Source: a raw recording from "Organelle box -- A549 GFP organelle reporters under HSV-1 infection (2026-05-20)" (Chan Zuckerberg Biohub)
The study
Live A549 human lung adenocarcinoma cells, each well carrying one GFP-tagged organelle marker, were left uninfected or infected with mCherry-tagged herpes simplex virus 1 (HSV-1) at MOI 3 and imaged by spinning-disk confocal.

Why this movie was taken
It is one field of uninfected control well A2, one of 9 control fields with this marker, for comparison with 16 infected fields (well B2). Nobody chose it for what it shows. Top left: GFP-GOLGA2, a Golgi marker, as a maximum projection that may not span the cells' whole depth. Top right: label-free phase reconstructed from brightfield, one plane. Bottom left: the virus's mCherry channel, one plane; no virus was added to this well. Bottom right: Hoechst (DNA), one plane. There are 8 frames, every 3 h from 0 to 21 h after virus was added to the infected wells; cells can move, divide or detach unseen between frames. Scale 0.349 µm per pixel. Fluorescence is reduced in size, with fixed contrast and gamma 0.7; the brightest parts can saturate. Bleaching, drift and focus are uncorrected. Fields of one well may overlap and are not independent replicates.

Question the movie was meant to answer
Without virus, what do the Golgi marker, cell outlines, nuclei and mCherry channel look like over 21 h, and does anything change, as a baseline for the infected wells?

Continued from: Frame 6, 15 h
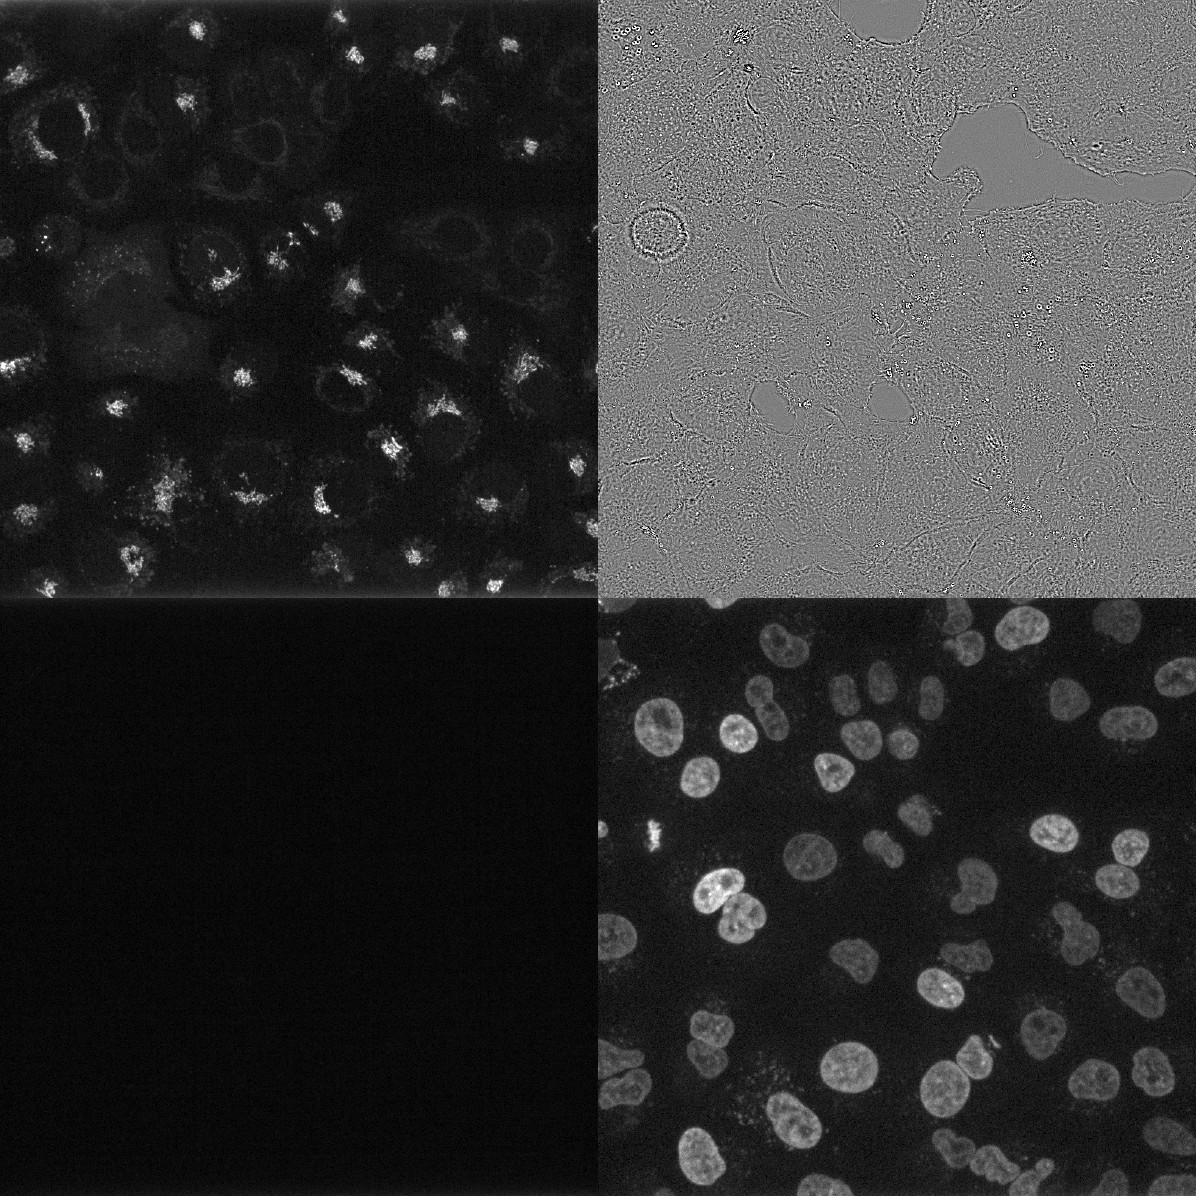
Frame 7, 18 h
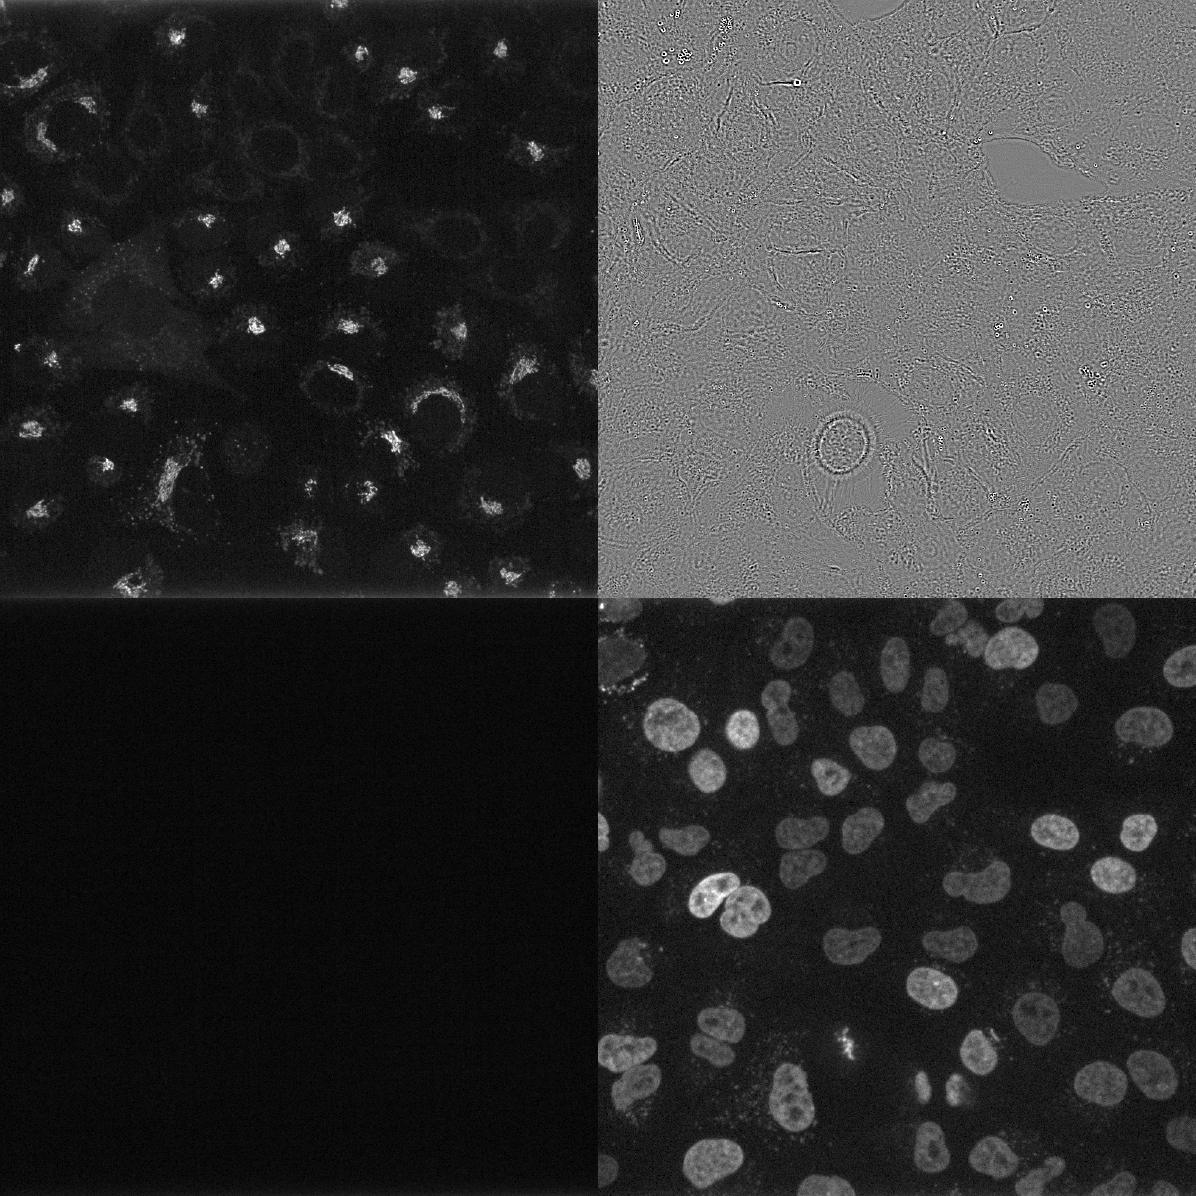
The control cells keep dividing, and neighbouring cells now show Golgi dispersal and recovery side by side. A lower-central cell with a large nucleus and compact Golgi at 15 h has rounded up on retraction fibres. Its chromosomes form a ragged plate, as in prometaphase or metaphase, and its GOLGA2 is only a faint haze, probably vesicles and small fragments too fine to resolve. Beside it, another interphase cell has become two compact, bar-like chromatin masses, as in late anaphase or telophase. A GOLGA2 cluster lies on the outer, spindle-pole side of each, consistent with Golgi reassembly beginning before nuclei re-form.

The upper-left metaphase cell has become two cells with interphase nuclei, each with a compact Golgi. The central cell with a large, round nucleus and scattered Golgi has divided unseen, also giving two compact Golgi.

One undivided cell's Golgi has opened into a long perinuclear arc, so interphase shape varies too. The cell-free gap has shrunk further. The binucleate and low-GOLGA2 cells persist, and mCherry stays dark.

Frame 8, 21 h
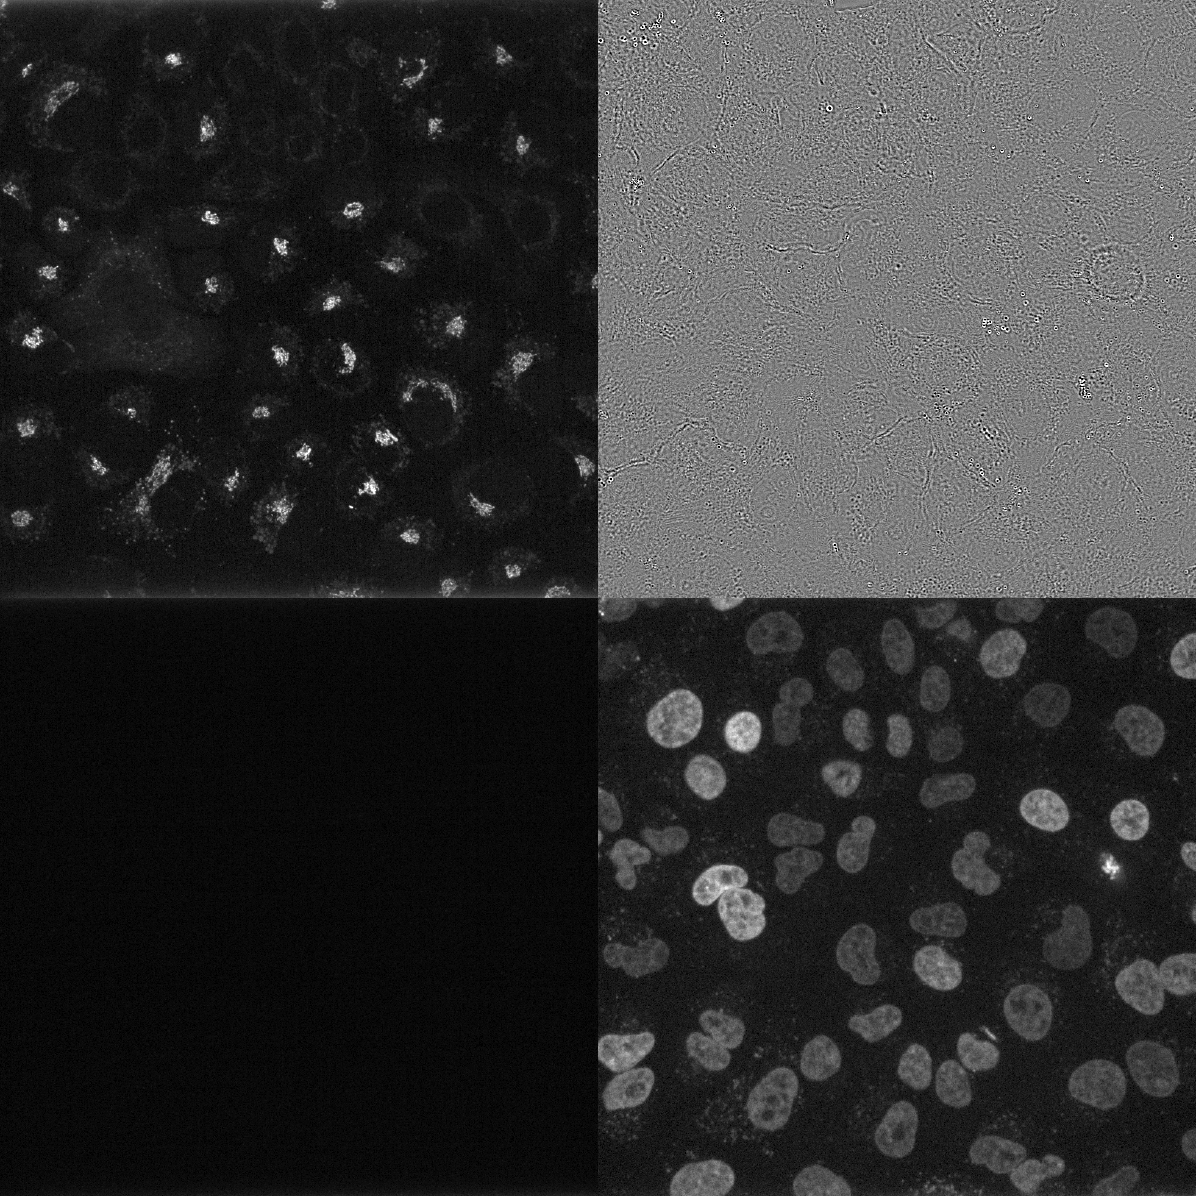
The control cells complete both visible divisions from 18 h and rebuild their Golgi within 3 h. The lower-central metaphase cell has become two flattened daughters, and the neighbouring anaphase/telophase pair now has smooth interphase nuclei. Each of the four nuclei has one main compact GOLGA2 cluster, with a small satellite near one, as expected when microtubules gather the fragments.

Low-GOLGA2 cells also keep cycling. In the upper centre, one large nucleus has become two small ones, both with faint perinuclear marker. At the right, a bright-Hoechst cell has rounded up with clumped chromosomes, as in prometaphase, and has almost no GOLGA2 signal, so dispersal cannot be judged there. Weak expression therefore remains likelier than a failing Golgi.

The undivided upper-left cell has gathered its two Golgi arcs into one elongated cluster, while a large lower-left cell, also undivided, keeps a stretched Golgi with many scattered puncta. Spreading has closed the last clear gap. The binucleate cell persists and mCherry stays dark. The baseline is therefore a proliferating culture whose Golgi fragments briefly around mitosis, while interphase Golgi range from compact clusters to arcs and, in a few cells, lasting scattered puncta.

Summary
These uninfected A549 cells grow, spread and divide, and the shape of their Golgi follows the cell cycle. GOLGA2 normally lies in one juxtanuclear cluster, probably gathered by microtubules and dynein. In mitosis it thins to a few spots or a haze, as when CDK1 phosphorylation of GOLGA2 blocks vesicle tethering [PMC6754406]; daughters then rebuild one main cluster each.

The movie samples this cycle repeatedly. At 6 h a new daughter pair had four GOLGA2 clusters, apparently two per nucleus, and by 9 h one per cell; new pairs at 12 and 15 h repeated the pattern. One cell had an intact Golgi at 6 h, was in metaphase at 9 h and was two daughters with compact Golgi by 12 h. An upper-left cell went from a compact Golgi at 12 h to metaphase spots at 15 h and two compact Golgi at 18 h. Both visible divisions at 18 h were complete by 21 h.

Nuclei rose from roughly 35 to 65, though cells may also have crossed the field edges. The two main islands had met by 9 h; cell-free area fell from about 28% at 0 h to 10% at 9 h and 2% at 15 h, and the last clear gap had closed by 21 h. Low-GOLGA2 cells persisted and divided.

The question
This field answers the question clearly for itself, but partly for the well, because fields may overlap and 3 h gaps hide transitions. Most interphase Golgi stay compact or crescent-shaped. Transient fragmentation accompanies mitosis (6–21 h), and some undivided cells have arcs or, in one large cell from 6 to 21 h, scattered puncta, so a dispersed Golgi alone does not indicate infection.

Outlines change from islands (0 h) to a near-continuous sheet (21 h). Nuclei multiply, and Hoechst signal falls in most cells. It falls by about half or more even in the undivided binucleate cell, so bleaching or dye loss must contribute besides any dilution by division; another control field of the well dims too. mCherry stays dark apart from a streak at 3 h on a probably autofluorescent fibre that persists in the GFP and Hoechst channels to 21 h. In one infected field, by contrast, mCherry rises from 6 h and GOLGA2 becomes widely scattered. No death was established here. Infected wells should be compared at matched times, with mitotic and low-GOLGA2 cells scored separately.

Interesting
1. All of the brightest interphase nuclei at 0 h belong to low-GOLGA2 cells, and daughters of low-GOLGA2 cells stay low. They may be a lineage with silenced or absent reporter and weaker dye efflux. But about half of the low-GOLGA2 nuclei have ordinary or dim Hoechst, so the association is partial and the cause uncertain. Anti-GM130 and anti-GFP staining would separate reporter loss from Golgi loss, and an ABCG2 inhibitor would test efflux.

2. The upper-left cell's Golgi wraps its nucleus at 0–12 h, splits into arcs at 15–18 h and is an elongated cluster on one side at 21 h, around what appears to be the same undivided nucleus, which enlarges by about a quarter. Interphase repositioning, perhaps with changing polarity, crowding or progress toward G2, is likely, though a projection can hide depth. Faster 3D imaging with centrosome and microtubule markers would test it.

3. The binucleate cell keeps two large, lobed nuclei for 21 h without visible division while neighbours divide. Failed cytokinesis followed by arrest is plausible, since A549 retains wild-type p53 [PMC6835885], but a long cycle or cell fusion is possible. Longer tracking with FUCCI, p21 staining and p53 knockdown would distinguish arrest from delay; imaging its formation would identify its origin.

